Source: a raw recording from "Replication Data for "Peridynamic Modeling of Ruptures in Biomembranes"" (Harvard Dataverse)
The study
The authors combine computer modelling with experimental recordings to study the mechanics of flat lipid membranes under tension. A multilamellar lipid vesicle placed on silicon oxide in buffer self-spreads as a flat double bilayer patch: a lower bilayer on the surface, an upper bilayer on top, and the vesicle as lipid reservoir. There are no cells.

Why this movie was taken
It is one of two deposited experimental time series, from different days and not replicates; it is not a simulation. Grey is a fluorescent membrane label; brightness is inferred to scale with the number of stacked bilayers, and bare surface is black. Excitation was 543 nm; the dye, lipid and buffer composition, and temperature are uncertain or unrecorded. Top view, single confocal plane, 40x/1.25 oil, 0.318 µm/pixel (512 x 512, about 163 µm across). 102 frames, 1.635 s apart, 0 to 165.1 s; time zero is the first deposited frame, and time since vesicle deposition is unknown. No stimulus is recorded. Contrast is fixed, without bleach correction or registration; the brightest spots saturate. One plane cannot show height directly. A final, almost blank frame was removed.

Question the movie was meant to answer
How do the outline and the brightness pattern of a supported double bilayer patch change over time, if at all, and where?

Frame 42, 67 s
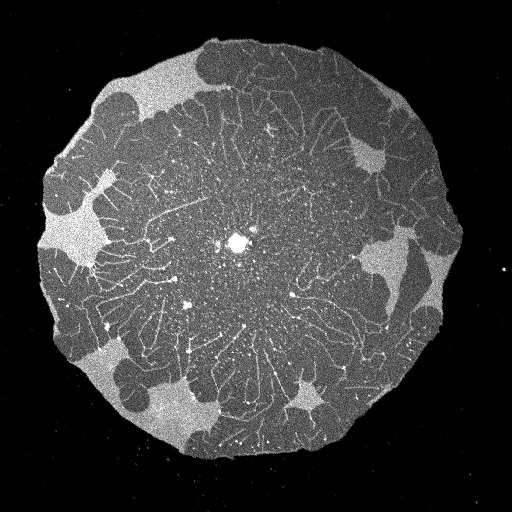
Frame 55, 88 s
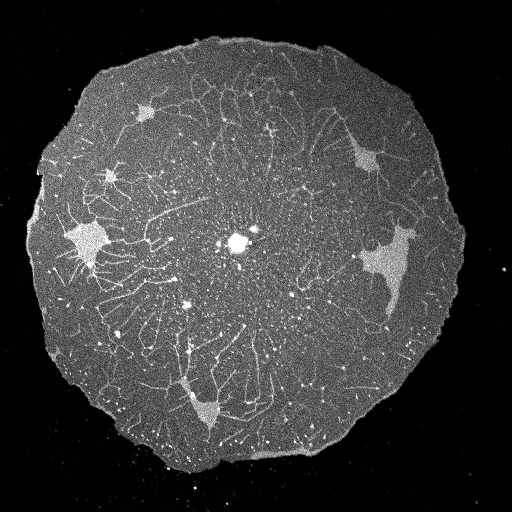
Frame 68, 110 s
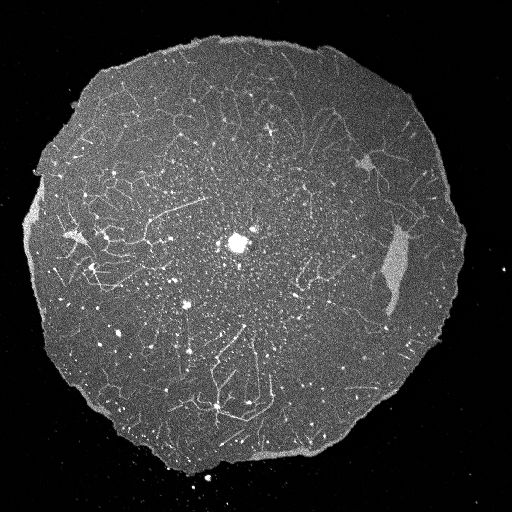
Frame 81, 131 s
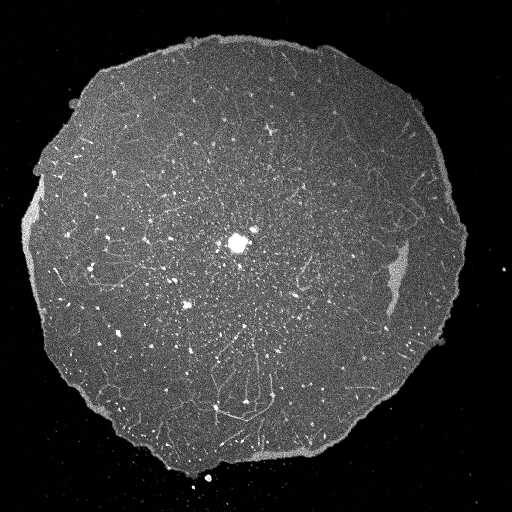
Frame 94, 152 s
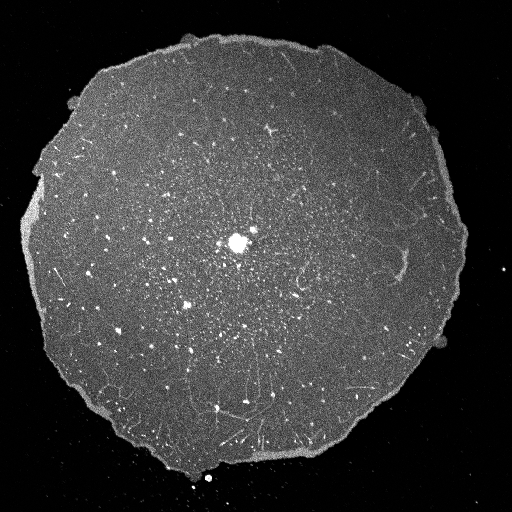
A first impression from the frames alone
A depleted rim grows a new double-bilayer-level hem whose inner edge stays put while the outer edge advances. Seen: after the upper bilayer has gone, strips at double-bilayer level appear along the rim, reach about two-fifths of it and widen outward. On the aggregate-rich flank the inner border keeps the same stepped shape from about 110 s to the end, so it looks like a trace of an earlier outline. Known: tank-tread rolling needs an upper bilayer supplied from inside. Inference: if the inner edge is open and pinned, lipid must enter the hem from the lower bilayer or along the rim. A surplus-filled lower sheet may therefore push outward and fold back, reversing the usual supply route. This is the part of the movie the simple rolling picture explains least.

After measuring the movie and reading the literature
Stripped membrane patch regrows a two-layer rim outside
In one movie, after parts of a flat two-layer lipid patch lost their upper sheet and stalled, a new band of two-layer brightness grew outward from the stalled edge, while its inner border stayed within 0.16 µm of its place in 151 of 155 directions measured.

No tracer or height data exist, so what feeds the new band, and how it folds, is inferred. What it looks like and how it moves is measured, in one movie.

When this double bilayer patch ruptures, the upper sheet opens in floral pores and feeds a burst of spreading. As a pore reaches the rim, that stretch stalls as a single sheet. The source paper's picture, upper sheet mobile and lower sheet fixed, would end there.

From about frame 43 a bright band appears along stalled stretches and widens as a wedge: inner border flat, outer border advancing. From frame 71 to 98 the inner border shifts <0.16 µm in 151 of 155 directions, while the outer moves more than that in 154. The same kind of boundary test sees motion where there is some: 4 of 4 upper-sheet islands had 37-81% of their outline move >0.5 µm in frames 58-70, the band's inner line 0%. The inner line resembles the stalled outline more than the final outer edge in 5 of 5 stretches. In 136 of 152 directions the rim was first single, so the band is mostly new. Its brightness is 1.81 times the adjacent sheet; two islands give 1.90 and 2.04.

Stranded lipid is the likeliest source. Islands and threads lose about 820 single-bilayer-µm2 between frames 55 and 100 while ground outside the frame-55 outline gains about 675. Wide rim remnants are absent by frame 54, yet 153 of 155 directions advance after frame 60. Three things limit this. The single sheet dims by 1-4%, from bleaching or lipid loss, and 4% would match the whole budget. Local loss and gain do not pair up. And onset runs along the rim in at least 2 of 5 stretches, one beginning beside a remnant, so remnants may seed it.

The first reader's open inner edge folded back on top remains possible. I prefer the mirror image: surplus sheet overruns the lower sheet's stuck edge and rolls on, leaving that edge buried as the static line. Island edges, which are free upper edges, retract; this line does not. But parts of island outlines are also pinned, so the preference is modest. On this reading tank-treading restarts with another supply rather than reversing.

The October movie does not repeat it: later ground is 0.9% double, against 35.6% here (thresholds not identical). Outward creep is not confined to band directions either; 170 of 205 others advance too.

The paper text I read does not describe the band, though its floral-rupture movie may show it. A perspective from the field calls the lower bilayer immobilised and sends leftovers into nanotubes. What is left as new is the band and its preserved outline. Bleaching a spot inside the band and one just inward of it would settle the supply.

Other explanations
1. LEFTOVER STRIP OF ORIGINAL DOUBLE BILAYER. For: 16 of 152 directions. Against: 136 of 152 were first single, median delay 25 s. As main cause 0.05.
2. LIPID ARRIVES ALONG THE RIM FROM RIM-ATTACHED DOUBLE PATCHES. For: onset runs from about 87 to 44 degrees (frames 43-98) and from about 203 to 174 degrees; the latter starts beside a remnant at 212-227 degrees seen until frame 52. So remnants may seed or start some stretches. Against: none remains by frame 54, and 153 of 155 directions advanced after frame 60. A band once formed could still carry lipid sideways; that is untested. As main route 0.15.
3. FOLD-BACK WITH A PINNED FREE UPPER EDGE (first reader). Not excluded. Against: island edges retract. 0.3.
4. DEPOSITION FROM SOLUTION. For: specks and a vesicle land outside the lower rim. Against: islands and threads lose about what the rim gains, and the band follows the outline. 0.03.
5. RESERVOIR OR DENSER LOWER SHEET SUPPLIES THE RIM. The single-sheet level falls 1-4% while the band grows; relaxation of a compressed sheet could contribute, and would also be interior supply. The central aggregate's signal barely changes (171 to 168, saturated). Contribution possible.
6. OPTICAL, STAGE OR PROCESSING ARTEFACT. Kymographs use raw frames smoothed spatially; the band is visible in single unprocessed frames. No z-projection was made. Blur can shave width and brightness but cannot make a strip 5 µm wide. 0.01.

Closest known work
NEAREST: PMC5102442 (opened; source). Same system, tank-tread edge and post-rupture spreading; differs in calling the lower sheet fixed and not describing a new double band.
PMC8399221 (opened, passages; Gözen perspective). Lower bilayer immobilised, upper rolls at the edge and ruptures; leftover upper regions wrap into nanotubes and compartments. Same leftovers; no band and no return of their lipid to the rim.
PMC9733850 (opened, passages). Compressed stacked bilayers on elastomer buckle, with tubes and vesicles as reservoirs in cited work. Surplus leaves the plane; strain is imposed and there is no self-growing rim.
PMC9097520 (search opening only). Patch-edge stability of fused bilayers.
WHAT IS LEFT AS NEW: a double-level band that starts at a stalled single-sheet edge and keeps that outline as its static inner line.
Not open here: Gözen 2010 Nature Materials, Gözen 2013 Soft Matter, Köksal 2019 ACS Nano, Rädler 1995 Langmuir (reference lists only). Sliding and rolling modes of spreading are recalled as established; not checked here.

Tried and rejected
Sector-by-sector pairing of interior loss and rim gain: inconclusive, interior sums vary by tens of µm2. Early rim bands as a motion control: median 12 nm/s, but over windows of only four frame intervals, so noise-limited; replaced by the island-outline control. Late 'new footprint' double fraction in July: 9.9% since frame 70, because the strip is narrower than the blur and lobes are included. Band-area trace before about frame 54 mixes in old remnants. My earlier statement that separate stretches start in their middle: clear in only about 1 of 5, withdrawn. Island matches of 23-28 µm in a check are islands that vanished, not motion. One overlay panel was mis-cropped. Ten searches found no description; key papers are closed, so absence is weak.

